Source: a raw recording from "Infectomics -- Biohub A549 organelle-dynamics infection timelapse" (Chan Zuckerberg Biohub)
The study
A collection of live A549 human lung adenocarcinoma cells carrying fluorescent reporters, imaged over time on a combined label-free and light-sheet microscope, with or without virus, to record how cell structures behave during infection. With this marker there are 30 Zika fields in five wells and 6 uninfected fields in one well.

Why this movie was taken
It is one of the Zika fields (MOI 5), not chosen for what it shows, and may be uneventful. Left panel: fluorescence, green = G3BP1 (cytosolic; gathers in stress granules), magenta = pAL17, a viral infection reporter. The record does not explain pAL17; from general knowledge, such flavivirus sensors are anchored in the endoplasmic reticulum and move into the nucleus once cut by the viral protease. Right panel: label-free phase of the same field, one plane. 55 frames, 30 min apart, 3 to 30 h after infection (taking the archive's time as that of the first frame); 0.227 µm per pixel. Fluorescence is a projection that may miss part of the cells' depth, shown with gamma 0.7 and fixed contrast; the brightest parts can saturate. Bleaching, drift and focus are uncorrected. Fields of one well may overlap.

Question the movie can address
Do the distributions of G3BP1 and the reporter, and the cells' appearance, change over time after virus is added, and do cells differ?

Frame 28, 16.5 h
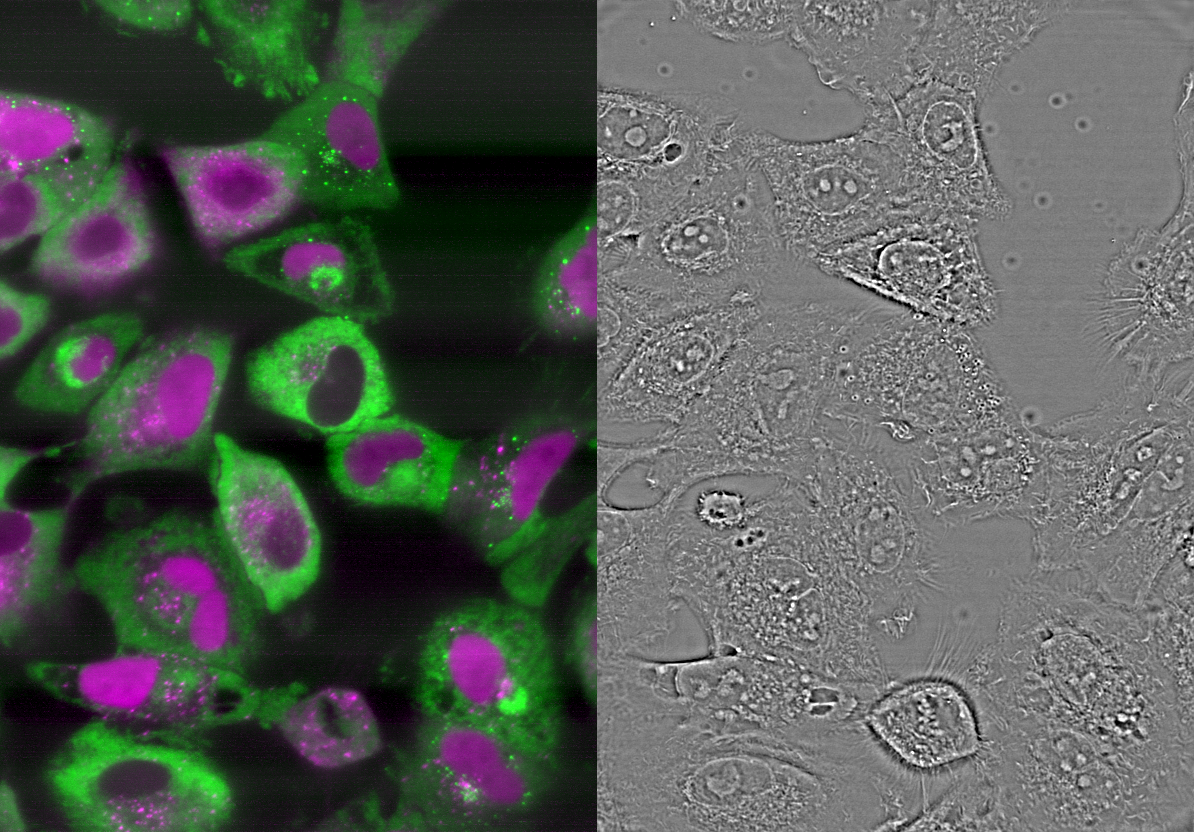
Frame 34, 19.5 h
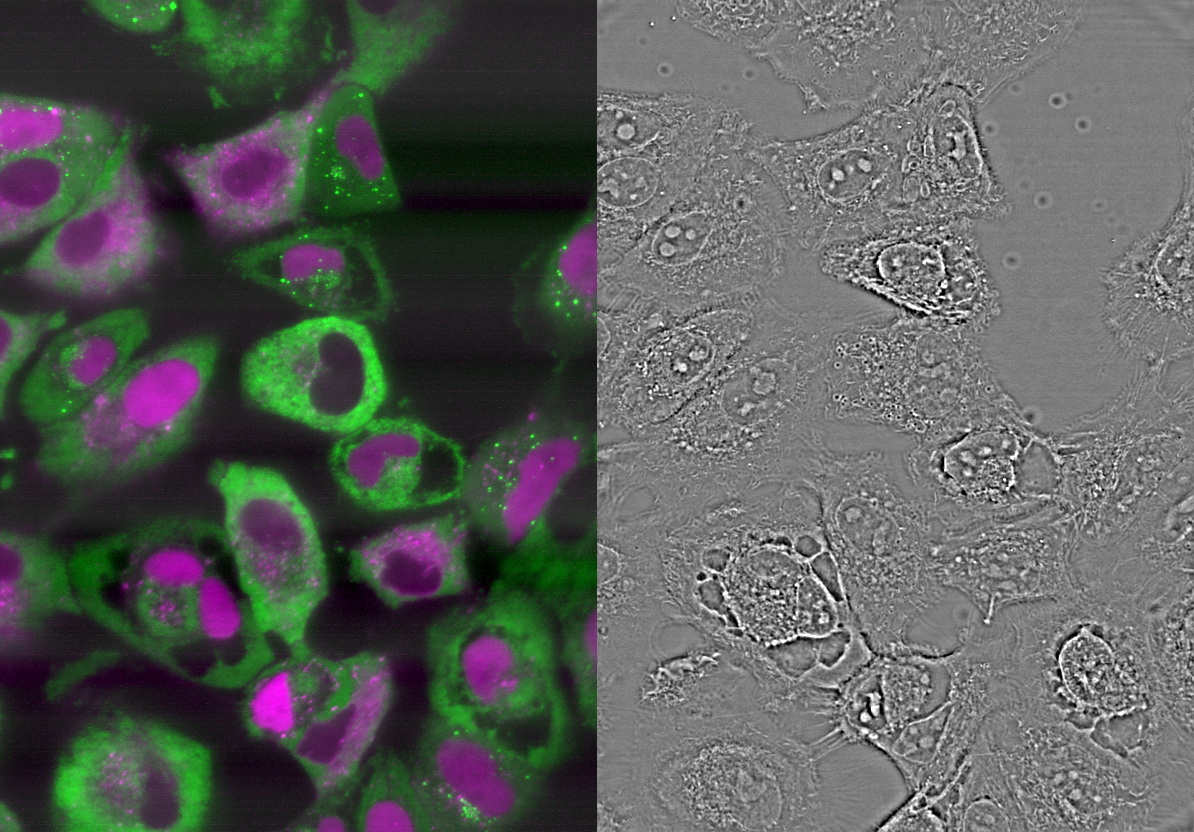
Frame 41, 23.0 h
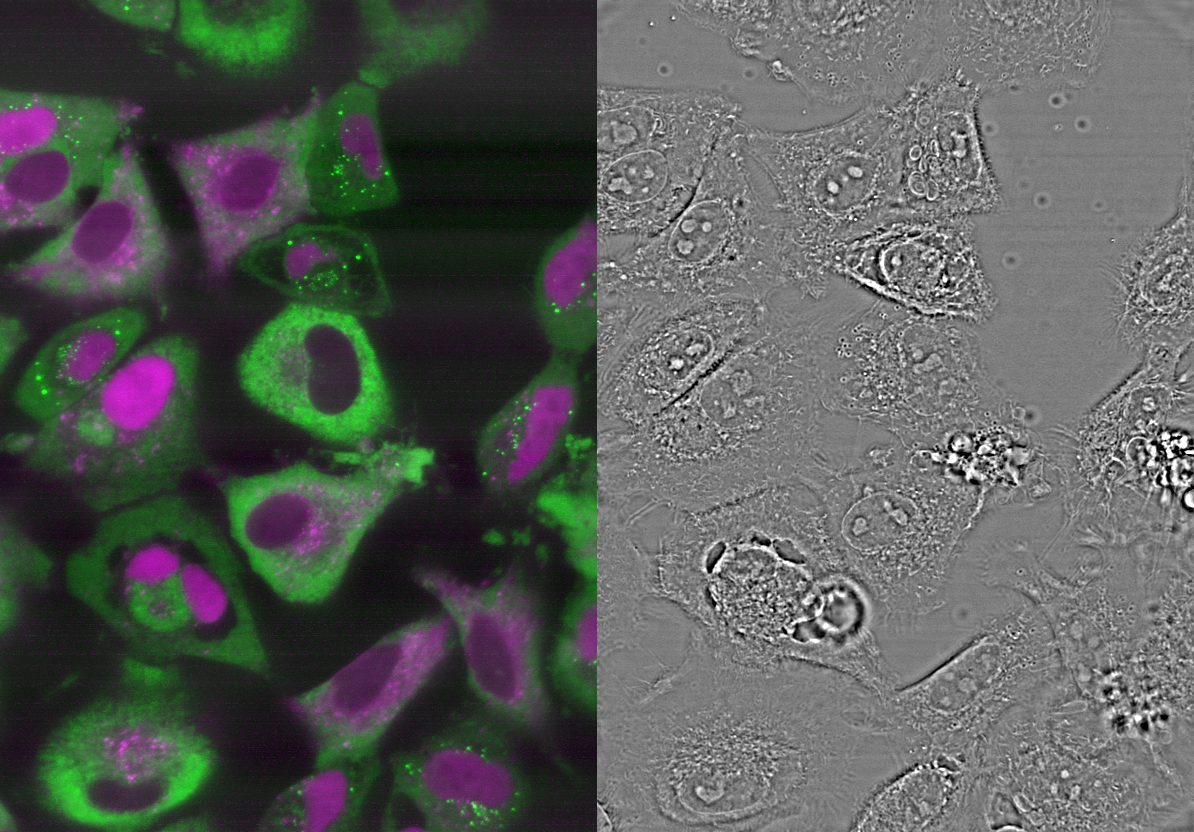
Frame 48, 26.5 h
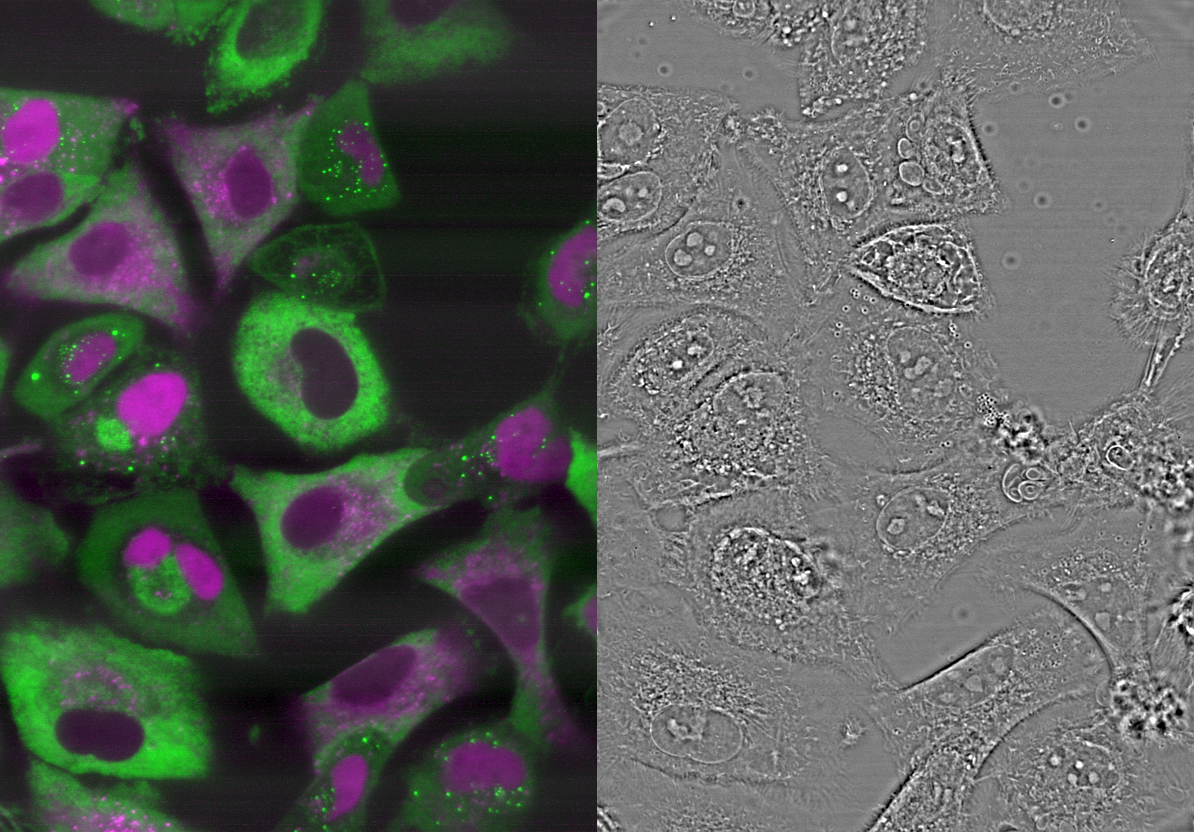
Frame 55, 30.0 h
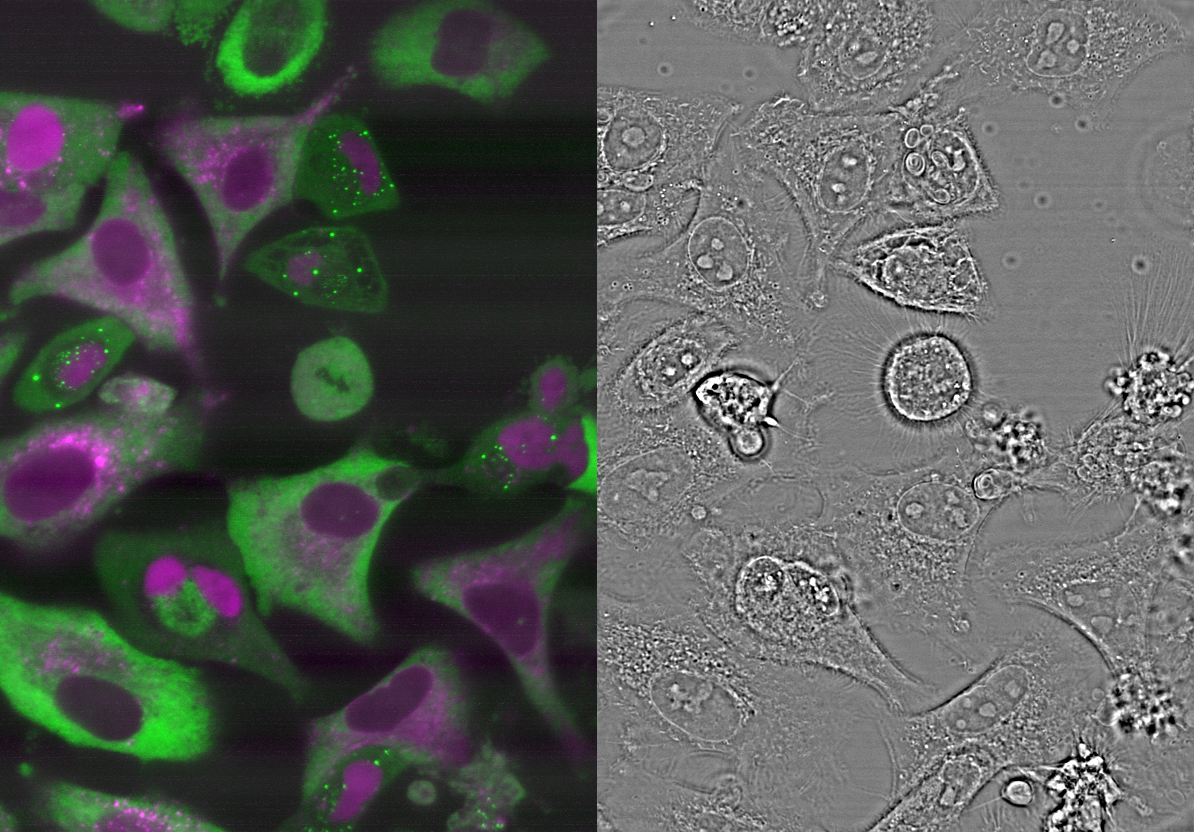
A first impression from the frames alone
A smooth, round juxtanuclear G3BP1 body takes over the place where pAL17 vesicles had clustered, then disappears within one interval at death. At 9.5 to 10.5 h this cell's pAL17 vesicles are packed beside the nucleus. From about 21.5 to 22 h a faint rounded G3BP1 domain occupies the juxtanuclear area, largely free of pAL17 puncta. It sharpens through 26.0 to 27.5 h while the remaining puncta lie scattered outside it and the peripheral cytosol becomes very dim in G3BP1. Small separate foci appear at 24.5 h, so two kinds of G3BP1 assembly coexist in one cell. By 28.0 h the cell has blebbed and the body is no longer visible, although a pAL17 sphere remains. A smooth body that grows over hours and excludes vesicles looks less like fused stress granules than like a viral replication zone holding G3BP1; this is inference. Other work reports G3BP1 associating with flavivirus RNA and replication membranes gathering at the microtubule-organizing centre.

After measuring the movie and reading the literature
G3BP1 gathers in a body beside the nucleus
In all four Zika-infected fields examined, some cells gathered the RNA-binding protein G3BP1 into a large body beside the nucleus, about 12 cells by eye, and no such body was seen in two uninfected fields from a single well; what the body is was not tested.

What cannot be decided comes first. No viral, ER or stress-granule marker was imaged and the raw volume was not available, so the claim that this is a replication zone is untested. The volume check, immunostaining, bleaching and cycloheximide tests cannot be run on these movies.

What is seen: in the target cell a G3BP1 body grows beside the nucleus from about 20 h and exceeds four times nearby cytosol by 25.5-27.5 h, at roughly 40 um2. It is lost when the whole cell blebs at 28 h, so its disappearance says nothing about the body itself. Similar bodies were seen by eye in about 12 cells across 4 of 4 infected fields, each from a different well. None were recognised in 2 of 2 uninfected fields, both from one well and denser. An imperfect detector agrees in direction: 10-14 hits per 100 nuclei against about 3, with many false hits and a miss of the target at frame 44.

Several details of the first reading weaken. The cytosol fell only about 17%. pAL17 vesicles were sparser inside in 12 of 13 frames, but on counts of 0-3, and diffuse pAL17 was not excluded. The body is mottled.

Did a compartment exist before G3BP1 entered? In the target the place was G3BP1-poor at 16.5-19.5 h (0.72-0.88), but my core disc could include nuclear signal. The second measured cell, in B5, was already enriched (1.62) when first measured. That is 1 of 2, and uninfected cells also show pAL17-rich juxtanuclear areas. I therefore do not claim this order.

Body and small foci may be related. In the oval D5 cell a crescent gives way to foci between 16.5 and 17.5 h; in a C5 cell this happens within one interval, 20.0-20.5 h. That is two cells, and exchange of material is inference. It favours condensate behaviour at least as much as a stable replication zone.

Could processing have produced it? Saturation and gamma cannot. Projection could exaggerate a thick region, but G3BP1 rose far more than pAL17; this argues against thickness without excluding it.

The nearest opened paper, PMC6613768, already places G3BP1 with Zika dsRNA in fixed Huh7 cells. PMC10830107 reports no enrichment in Zika replication organelles in RNase L-knockout A549. What is left as new is the live growth over hours, and in two cells the replacement by foci. The foci should not be named stress granules without a marker, since wild-type A549 are reported to make RNase L bodies after dsRNA.

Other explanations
(1) Stress-granule-like or RNA condensate gathered beside the nucleus, about 0.25. For: foci replace the body between 16.5 and 17.5 h in the D5 oval cell and within one interval, 20.0-20.5 h, in a C5 cell; foci coexist in the target. Against: broad mottled area, one place per cell. Untested: PABP, TIA1, eIF3, cycloheximide. (2) Aggresome or centrosomal deposit in a dying cell, about 0.15. For: juxtanuclear position; target dies at 28 h. Against: two bodies gave way to foci in cells that had not yet lysed. Untested: vimentin, gamma-tubulin. (3) Thicker cytosol, focus or projection, about 0.05. For: only a 2D projection was available, not the volume. Against: pAL17 did not rise in proportion (0.92-1.46x against 3-4.7x for G3BP1). pAL17 has a different distribution, so it is an imperfect thickness control. (4) Artefact of the tagged G3BP1 during infection, about 0.05: uninfected cells carry the tag without bodies, but endogenous G3BP1 was not seen.

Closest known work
Nearest: PMC6613768 (passages opened), fixed Huh7, Zika, 1 day: G3BP1 strongly colocalises with dsRNA, partly with NS5, and co-purifies with replication membranes. Same: G3BP1 relocates in infected cells. Left as new here: live growth over hours in single A549 cells and replacement by foci in two cells, without a viral marker. PMC10830107 (passages opened), RNase L-knockout A549, Zika 24 h: about 10% of infected cells have stress granules, viral RNA depleted from them, G3BP1 not enriched in replication organelles; wild-type A549 are said to form RNase L bodies, not stress granules, after dsRNA. PMC10754076 (passages opened): live ER imaging of perinuclear main replication compartments. PMC13517270 (passages opened): juxtanuclear toroidal Zika compartment. PMC5531678 (passages opened): TIAR at perinuclear Zika RNA/NS1; cites JEV capsid-Caprin-1 sequestering G3BP1 perinuclearly. PMC12282152 (abstract only): an arterivirus recruits G3BP1 to replication sites. Passages, not whole papers, were read.

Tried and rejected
Detector 1 circled cell edges: 36-82 hits per infected field, 25 and 36 in controls; not used because the ranges touch. Detector 2, 8 frames per movie: 22/153, 14/127, 30/237, 20/201 hits per nuclei in infected fields (14.4, 11.0, 12.7, 10.0 per 100) against 9/320 and 11/337 in controls (2.8, 3.3). Limits: infected hits include many edges (most shown in C5 are edges or compact foci), the same cell can count in several frames, and it gave 0 hits in D5 frame 44 although the target body is plain there, so it misses real bodies. Control fields are denser, which can suppress hits. All 19 control hits displayed (of 20) looked like edges or bright cells, unblinded. The detector's nuclear-reporter cut-off did not discriminate: 80 of 86 infected hits but also 10 of 20 control hits passed, so it does not prove a link with reporter cleavage. Peak search in a check drifted to cell edges before frame 38. A check returned nothing.

